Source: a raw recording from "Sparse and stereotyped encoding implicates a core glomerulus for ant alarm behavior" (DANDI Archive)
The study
The authors image odour-evoked calcium in the antennal lobe of living clonal raider ants (Ooceraea biroi), giving alarm pheromones, general odorants or paraffin oil (negative control), to ask how alarm pheromones are represented across glomeruli and how alike this is between individuals.

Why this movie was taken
It is one recording of many, from the unilateral alarm pheromone set, and was not chosen for what it shows. A worker 97-104 days into adulthood (ObirOrco-QF2, 15xQUAS-GCaMP6s, ie1-DsRed) received 48% 4-methyl-3-heptanone from 2.3 to 7.3 s. GCaMP6s is in olfactory sensory neuron axons, which end in glomeruli, and brightens as calcium rises. Right antennal lobe; up is lateral, right anterior, but the picture may be rotated or mirrored. Left: fluorescence, dim planes brightened. Right: rise over the first two volumes, black 0% or less to white +153%; falls are not shown. Maximum projection of 8 of 33 planes, 35-140 µm deep, so depths overlap. Planes were shifted against sideways movement; movement or depth drift can still cause speckle, patches or bright edges at right. Bleaching was not corrected. 40 frames, about 1.2 s apart, 0-47.18 s; 0.385 µm per pixel.

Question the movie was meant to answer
Does calcium in the antennal lobe change around the odour pulse, and if so where, when and for how long?

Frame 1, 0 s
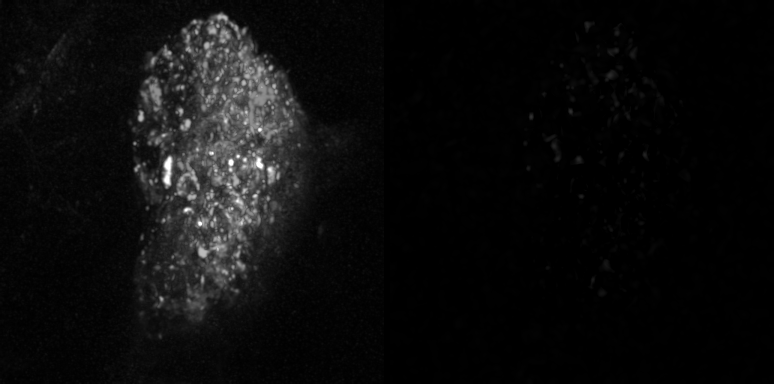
The antennal lobe is resting, about two seconds before the alarm pheromone arrives. It is the ant's first olfactory relay. Sensory neurons in the antenna express odorant receptors together with the co-receptor Orco, and in insects generally, neurons sharing a receptor send their axons to the same glomerulus. Odour opens the receptor channels, spikes travel down the axons, and calcium enters the terminals, driving transmitter release onto projection neurons and local interneurons. GCaMP6s sits only in the sensory axons here, so it reports input to the lobe, not the lobe's output.

The labelled axons fill an elongated lobe with many small, closely packed patches, fitting the hundreds of glomeruli known in this species, though single patches cannot be assigned to single glomeruli with depths overlapping. A few compact spots are very bright. They could have dense axons, strong expression or high resting calcium, or be autofluorescent, so brightness alone does not mean activity.

The change map holds only faint scattered flecks, with no glomerulus-sized group rising. This volume is part of its own baseline, so near-zero change is partly built in. The test is whether 4-methyl-3-heptanone recruits a few glomeruli or many, and how long their terminals stay loaded with calcium.

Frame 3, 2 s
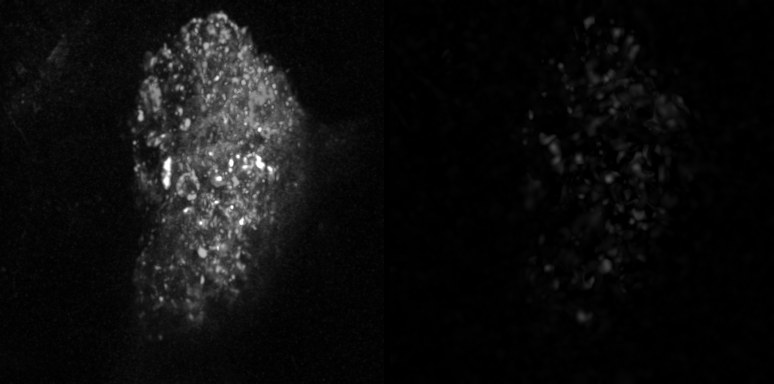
The sensory axons show no clear odour response yet, although the alarm pheromone pulse is just beginning as this volume is recorded. The odour must still reach the antenna, open receptor channels and send spikes to the terminals, and GCaMP6s takes time to brighten, so at most the earliest part of a response could be caught here.

The change map does rise slightly, but as weak specks and small patches scattered over nearly the whole lobe, with no glomerulus standing well above its neighbours. This is also the first volume outside the baseline, so ordinary fluctuations now show more fully. Several bright spots in the middle of the lobe look rearranged compared with the previous volumes, which suggests that the tissue moved slightly in depth. Early calcium entry in some terminals cannot be excluded. If it is real, it should grow in the same places over the next volumes.

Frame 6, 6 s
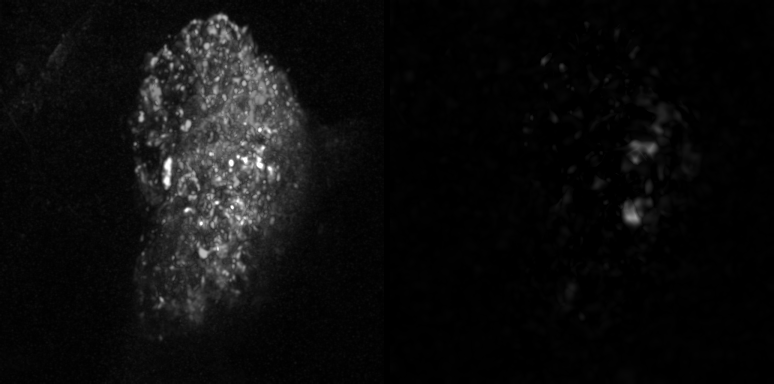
A few groups of sensory terminals are now filling with calcium while the alarm pheromone is still flowing, so the receptor neurons that detect 4-methyl-3-heptanone are probably driving a small part of the lobe. Two compact, glomerulus-sized patches, on the probable anterior side about midway along the lobe, appear faintly at about 5 s and brighten in place by 6 s. The upper one is clearer at first, but the lower one climbs faster and is now the strongest. A weaker rise lies just beyond the upper patch. The lag of a few seconds after valve opening could combine odour delivery, spike-driven calcium entry and slow GCaMP6s brightening.

The scattered specks strengthened at about 4 s and then faded, so they were mostly movement rather than early calcium entry. Drift could still contribute to the patches, but it would not readily make two sites grow while most of the lobe quietens. Most of the other terminals show no clear rise, suggesting sparse input so far.

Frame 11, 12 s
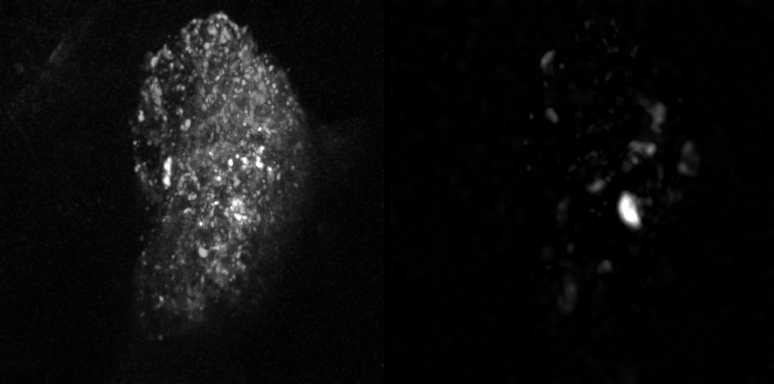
One group of sensory terminals now dominates the response and stays loaded with calcium after the alarm pheromone stops. The lower of the two early patches climbs steeply until about 8 s, spreads its brightest core slightly by 10-11 s, and has not clearly fallen by 12 s, nearly 5 s after the pulse. It also now stands out in the raw fluorescence. Its core is at the top of the display scale, a rise of about 150% or more, so the exact peak is hidden. GCaMP6s decays slowly, but such persistence probably also needs continued firing, perhaps from odour lingering at the antenna, or slow calcium clearance.

Several other terminal groups receive weaker, graded input. The upper patch peaks near 9-10 s at less than half the dominant rise, while the one beyond it peaks at 8-9 s and is already declining. Weak patches at the probable anterior margin, at the lateral end of the posterior margin and, more faintly, near the medial end grow in place from about 6-7 s and persist, so they are probably odour-driven too. A smaller central patch appears abruptly at 7 s, drops by about a third and then holds, so it is less certain. A thin arc that comes and goes is probably movement. Most of the lobe still shows no rise.

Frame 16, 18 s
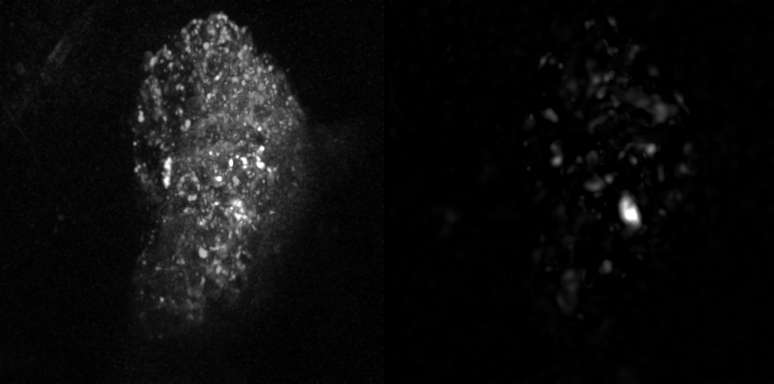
The most strongly driven sensory terminals are beginning to lose calcium, but slowly. The dominant patch keeps its place and stays near its maximum until about 14-15 s. Its brightest core then shrinks, clearly by 17-18 s, though it still far exceeds every other site almost 11 s after the pulse. Receptor firing is probably waning as odour leaves the antenna, while pumps and exchangers clear calcium from the terminals; slow GCaMP6s decay stretches the signal, and bleaching could add slightly to the fall.

The weaker sites lose a larger share of their rise. The patch at the probable anterior margin falls by about a third by 18 s but is still visible, and the one at the lateral end of the posterior margin falls by about half. The upper patch drops by about a third by 14-15 s, then seems to recover at 17 s. This fits terminals with smaller input returning to rest earlier.

That apparent recovery coincides with small rises that appear together at 17 s over the lateral half and midway along the posterior margin, while the patch beyond the upper one turns diffuse. Such a simultaneous, patchy step suggests depth drift rather than new glomeruli being recruited, and it makes the latest small declines less certain.

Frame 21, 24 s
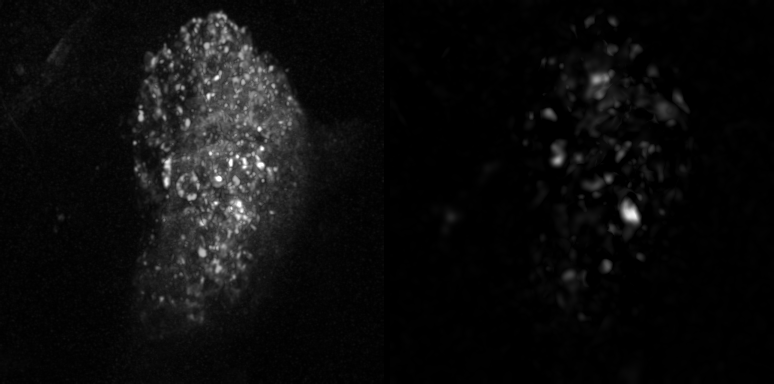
The most strongly driven sensory terminals continue to clear calcium, yet they are still well above baseline about 17 s after the alarm pheromone stopped. The dominant patch stays in place while its bright core shrinks and dims gradually, with no second rise. This fits receptor firing winding down while calcium is pumped out, slowed by GCaMP6s decay and perhaps by lingering odour. The upper patch loses more of its contrast and by 22-24 s is hard to tell from the specks around it, and the weak patch at the probable anterior margin falls to about a third of its peak, so the weaker input has largely ended or is masked.

Meanwhile a patch in the lateral part of the lobe and another midway along the probable posterior margin strengthen together, and by 24 s each has nearly doubled since 18 s. Late or spontaneous activity is possible, but these increases come long after the pulse, among scattered specks, while a bright elongated structure on that margin dims and changes outline in the raw fluorescence. Slow depth drift is more likely, and it could also contribute to the dominant patch's decline.

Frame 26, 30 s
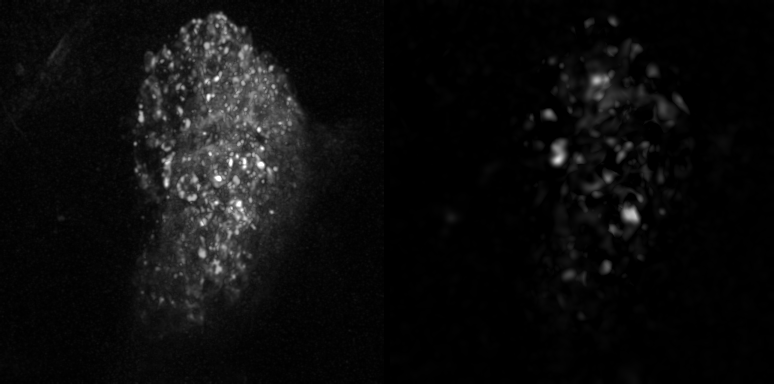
The sensory terminals that responded most strongly are still losing calcium, slowly and without a second rise, and remain above baseline nearly 23 s after the alarm pheromone stopped. The dominant patch stays in place while its core dims gradually and retreats from its upper end. This gradual fall fits waning receptor input and continued calcium clearance. It has now outlasted what GCaMP6s decay alone would probably explain, so some lingering odour or slow calcium removal is likely, though drift could distort the time course.

The patch on the probable posterior margin brightens steadily and by 30 s rivals the dominant one. A delayed glomerular response is possible, but the bright elongated structure right beside it thins and fades in the raw fluorescence over the same seconds, while its lateral end, where the patch lies, takes on a new outline, and thin curved edges sharpen elsewhere. Tissue moving slowly through depth therefore explains it better. The lateral patch rises a little further in step with it, which fits the same drift and adds no evidence for new odour-driven input.

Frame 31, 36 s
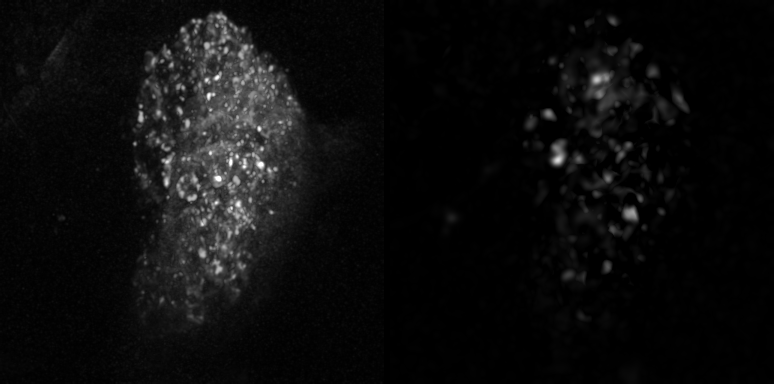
The strongly driven sensory terminals are still returning toward rest, almost 29 s after the alarm pheromone stopped. The dominant patch stays in place and loses about a quarter of its remaining rise between 30 and 36 s, without a second rise, but it remains clearly above its starting level. The slow fall fits continued calcium clearance with little or no fresh receptor input. With such a long tail, though, a residual rise caused by altered depth can no longer be separated from calcium that is truly still elevated.

The patch on the probable posterior margin has stopped climbing and roughly holds its level, so by 36 s it is brighter than the fading dominant patch. A small neighbour on the same margin becomes clearer by about 33-34 s and then persists, while the lateral patch and the thin anterior edge barely change. Late activity is possible, but tissue settling at a slightly different depth would more readily leave such fixed, scattered increases. No glomerulus-sized group shows a convincing new odour response.

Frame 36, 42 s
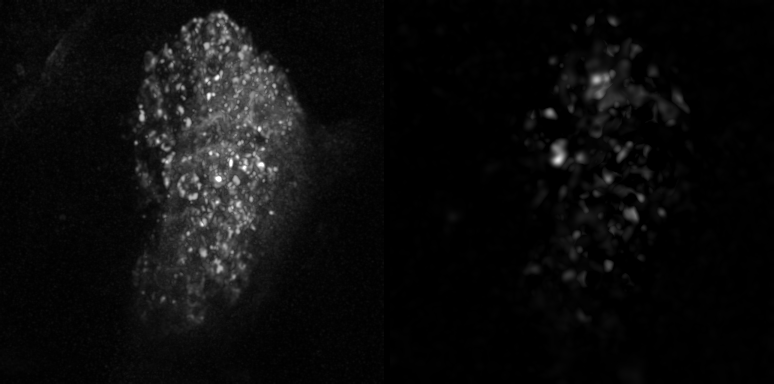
The terminals that answered the alarm pheromone keep drifting back toward rest, now nearly 35 s after the pulse ended. Their patch holds its place but dims throughout these seconds, losing over a third of its remaining rise by 42 s, and no longer stands far above the specks around it, with no sign of renewed firing. Pumps and exchangers have probably removed most of the odour-evoked calcium, though bleaching or depth drift could contribute to the last part of this fall, and the small residue cannot be read as continuing input.

The patch on the probable posterior margin stays nearly constant and is now clearly the brightest site. It rose late and has not decayed, unlike the odour-driven patch, which fits a lasting shift in depth better than a glomerular response, although sustained late activity cannot be ruled out. The lateral patch also roughly holds, and faint specks appear toward the medial end by 41 s, scattered like earlier movement. No new group of terminals convincingly responds.

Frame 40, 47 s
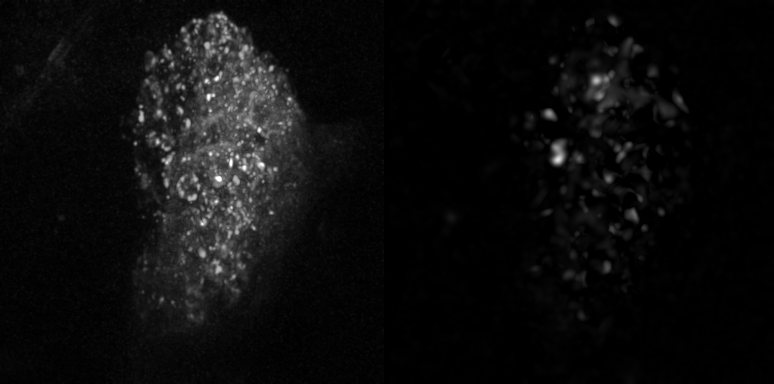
The antennal lobe ends the recording with little new activity. The terminals that answered the alarm pheromone keep their place and are a little dimmer than at 42 s, leaving a small residue about 40 s after the pulse ended. Most of their odour-evoked calcium has probably been cleared, but this remnant is now no larger than changes that drift could produce.

The patches on the probable posterior margin and in the lateral part barely change, and the surrounding specks keep nearly the same pattern. Such a fixed pattern fits tissue resting at a shifted depth, although steady late calcium remains possible.

Across the movie, the best-supported response is sparse: one strongly driven group of terminals and several weaker ones, rising from about 5-7 s. The dominant group stays near its maximum from about 8 to 14 s and then declines over tens of seconds, while most of the weaker ones fade sooner. One trial without its own paraffin oil control cannot show that this was specific to 4-methyl-3-heptanone, and inhibition would be invisible here because falls are not shown.

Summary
In the antennal lobe, olfactory sensory axons deliver odour input to glomeruli, and GCaMP6s in these axons reports calcium entering their terminals. Before and at the start of the alarm pheromone pulse (0-2 s), the lobe showed only faint, scattered changes. From about 5 s, two compact groups of terminals on the probable anterior side, midway along the lobe, filled with calcium. The lower group came to dominate, stayed near its maximum from about 8 to 14 s (a rise of about 150% or more), then fell slowly. It was still clearly raised at 24 s, and only a small residue remained by 47 s. Weaker sites, including one beyond the upper group, one at the anterior margin, one at the lateral end of the posterior margin and a faint one near the medial end, rose from about 6-7 s and had mostly faded by 24-30 s. Spike-driven calcium entry followed by waning receptor firing and calcium clearance probably explains this sequence, stretched by slow GCaMP6s decay and perhaps lingering odour. From about 17 s, patches also rose in the lateral half and midway along the posterior margin and did not decay. Depth drift explains these better: similar late rises, with the same bright structure fading, occurred in two other trials of this ant.

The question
Partly answered. Calcium very probably rises after odour onset in one strongly driven, glomerulus-sized group of terminals, with several weaker sites. The growth in place at 5-6 s, the plateau at 8-14 s and the smooth decline to 24 s show this best, and a second 4-methyl-3-heptanone trial in this ant drove the dominant, upper, posterolateral and medial sites again. Sparse input agrees with other work in this species, where only a few of about 500 glomeruli responded to this odour (PMC11265976). The rise outlasts the pulse by at least 17 s. Its end is uncertain, because by 36-47 s drift-like changes are as large as the residue, and bleaching was not corrected. The number of responding glomeruli is also uncertain because depths overlap. A 4-methyl-3-heptanol trial in this ant gave a different pattern, which argues against a purely mechanical response, but without a paraffin oil trial odour specificity is unproven, and inhibition cannot be seen.

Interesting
1. Terminal groups differed in timing: the upper patch was clearer first, yet the lower one grew larger and lasted longer, as it did in the second trial. Their receptors could differ in sensitivity or adaptation, or their terminals in presynaptic inhibition. Confidence is fairly high for the difference, low for its cause. A concentration series with repeated trials and single-plane imaging, then blocking GABA receptors, would test this.

2. The posterior-margin patch rose late and stayed high, while the bright structure beside it lost over half its fluorescence and changed outline; the lobe as a whole lost about 13%. That structure was bright again at the start of each of the other two trials in this ant and faded in each, so drift within each trial is most likely. Delayed input or suppression of a neighbour is possible, with low confidence. Paraffin oil trials and a calcium-independent structural label imaged alongside GCaMP6s would separate these.

3. A beaded ring of labelled axons about 8-10 µm across, with a dim centre, lies midway along the lobe toward its posterior side. It is partly visible from the start and most complete from 24 s, probably as drift brings it into focus. Sensory terminals may line a glomerulus's rim, as in hornets, where they form claw-like endings in the outer rim (PMC5469875). Confidence is low in a projection; high-resolution stacks with synaptic and projection-neuron labels would test it.

